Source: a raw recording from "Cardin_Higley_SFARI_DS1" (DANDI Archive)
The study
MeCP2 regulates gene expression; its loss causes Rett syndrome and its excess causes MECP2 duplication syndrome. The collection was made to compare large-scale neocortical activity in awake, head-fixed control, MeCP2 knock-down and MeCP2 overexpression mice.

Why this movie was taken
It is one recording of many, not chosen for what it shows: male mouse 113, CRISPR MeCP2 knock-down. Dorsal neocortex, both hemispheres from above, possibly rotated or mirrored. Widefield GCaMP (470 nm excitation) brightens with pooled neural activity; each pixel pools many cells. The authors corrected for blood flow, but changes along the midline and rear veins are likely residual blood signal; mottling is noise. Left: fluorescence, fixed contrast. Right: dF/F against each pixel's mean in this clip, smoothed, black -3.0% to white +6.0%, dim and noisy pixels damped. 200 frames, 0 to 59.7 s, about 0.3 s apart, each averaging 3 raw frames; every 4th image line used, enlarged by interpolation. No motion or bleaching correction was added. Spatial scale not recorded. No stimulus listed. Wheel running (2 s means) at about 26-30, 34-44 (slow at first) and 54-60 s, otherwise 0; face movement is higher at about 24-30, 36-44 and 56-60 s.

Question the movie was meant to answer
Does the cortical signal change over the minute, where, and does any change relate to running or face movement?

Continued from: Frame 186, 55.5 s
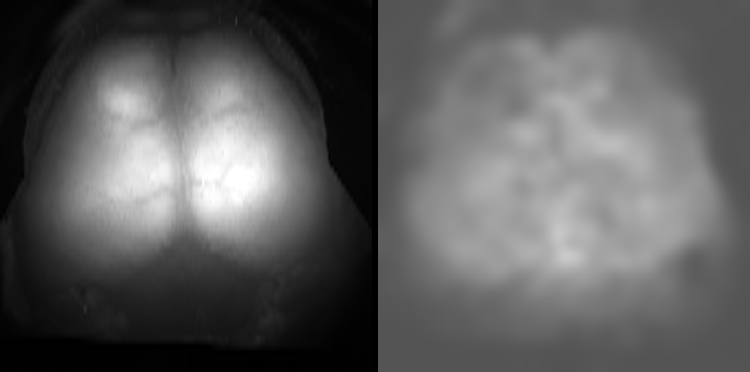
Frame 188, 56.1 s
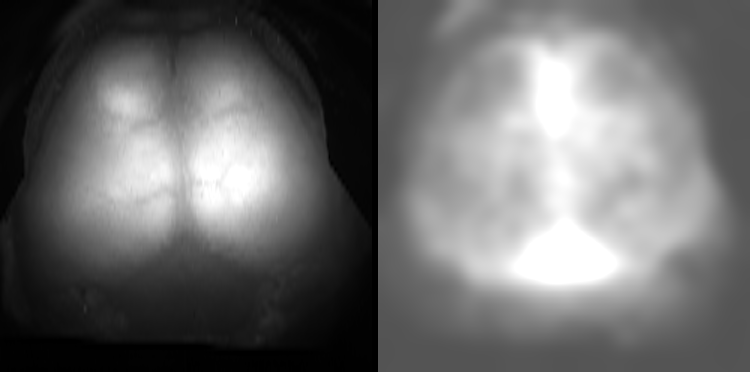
The active state deepens across both hemispheres as running continues and face movement rises, but the midline now outpaces the cortex. Most of the gain within the hemispheres comes by 55.8 s, when middle and posterior cortex reach roughly 3.5-4% above their mean, and it then largely levels off. The band that stood out in one hemisphere at 55.5 s gains a partner in middle cortex on the other side, making bilateral motor or limb somatosensory recruitment more plausible. Lateral frontal cortex still lags, as at both earlier onsets.

The sinus junction and front midline pass the display limit by 55.8 s and keep spreading through 56.1 s, linked by a weaker strip. The sinuses have gained more than the cortex since the first step at 55.5 s, as at the second bout, so the cortex does not clearly lead. Continued sinus growth while lateral cortex levels off suggests a separate venous component, which smoothing and light scatter spread into medial cortex. Medial motor and retrosplenial activity therefore cannot be judged.

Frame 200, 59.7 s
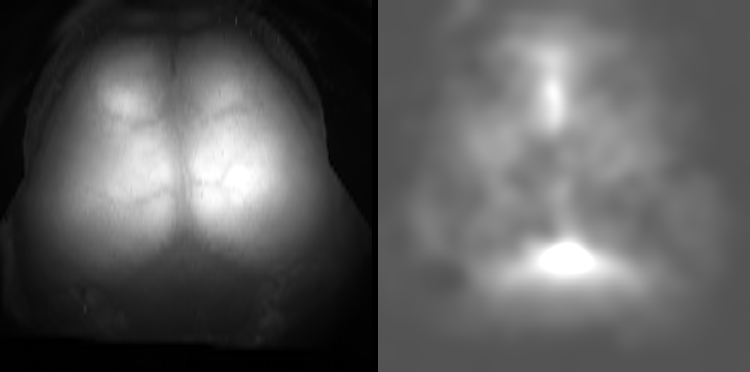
The cortex loses about half of its onset response within about a second and then holds a lower plateau while the mouse keeps running and face movement stays high. Both hemispheres fall from about 3.5% above their mean at 56.1 s to about 1.5% by 57.3 s, stay near 2% from 57.6 to 59.4 s, and end near 1.5%. In other mice, noradrenergic axon activity peaks as whisking starts and then falls steeply, while cholinergic activity is sustained [PMC10238096]. A fading noradrenergic component over steadier drive could give this shape. Wheel speed also averages lower, 18 cm/s at 58-60 s after 33, and vessel dilation could deepen the fall.

Middle cortex stays about 1% or more above neighboring cortex on both sides, as clear paired patches at 56.7 s and again at 59.7 s, supporting bilateral limb somatosensory or motor recruitment on top of the global response. Lateral frontal cortex stays lower.

The sinus junction becomes lopsided at 57.9 and 58.5 s, broadens at 59.1 s, then contracts, without a matching sideways shift of the vessels, so the cause is unclear. All three bouts thus show broad activation that is strongest near onset, but its neural share and any MeCP2 effect remain unresolved.

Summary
The dorsal neocortex alternates between a quiet resting state and brief, bilateral raised activity. When many neurons fire, calcium enters and GCaMP brightens; in other mice, cholinergic and noradrenergic axons across the cortex follow face movement and walking [PMC10238096], and such arousal input probably contributes here. At rest (0-25 s), both hemispheres average about 0.9% below their mean for the minute, with shared swings of about 1%. From 25.8 to 27.6 s they rise to nearly 5% above it as running begins, then subside and are back at the resting level by 30.6 s, with an undershoot only at the lateral rim. A weaker rise begins at 35.7 s, holds near 3% until 38.4 s and fades as the wheel slows. A third begins at 55.5 s, reaches 3.5% at 56.1 s, then holds near 2%. Larger swings over the sagittal sinus and its rear junction probably reflect blood.

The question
Largely answered for the signal. Both hemispheres brighten in all three bouts, most in middle and then posterior cortex, while lateral frontal cortex lags (25.5 versus 27.6 s; 35.4 versus 36.3 s; 55.2 versus 56.1 s). Each rise falls close to when both running and face movement increase. Because both are 2 s averages, low early wheel values may mean a late start, and neither can be ranked as the cause. In another clip of this mouse the cortex rises briefly by over 2% without running, so running is not required. Simultaneous sinus changes leave the neural share uncertain. A recording from one control mouse shows a similar broad, sinus-accompanied rise, but single animals cannot reveal a MeCP2 effect.

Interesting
1. The response is strongest near onset. In the second bout it declines with wheel speed (36, 24, 12 cm/s) while face movement stays high; in the first it falls without slower average running. Transient noradrenergic input, slower running or vessel dilation could explain this. The shape is clear, its cause is not. Frame-by-frame wheel and pupil records, transmitter sensors and a GFP control would test it.

2. Paired middle-cortex patches stand about 1% above their surroundings for most of each bout (27.6, 38.4, 56.7, 59.7 s) and vanish when the wheel stops (30.3, 43.8 s). The control mouse shows similar patches while running. Limb somatosensory or motor recruitment is likely, though face movement follows nearly the same course. Atlas registration and paw-stimulation mapping would help.

3. The sinus signal follows its own course: its deficit stays deep as cortex begins to recover (53.4 s) and its excess outlasts cortical activation (30.0 s). Large midline veins lose blood at running onset in other mice [PMC11931294], which fits the brightening. The vessels do not shift sideways enough to cause it, though movement in depth is untested. Reflectance imaging of blood volume would settle this.

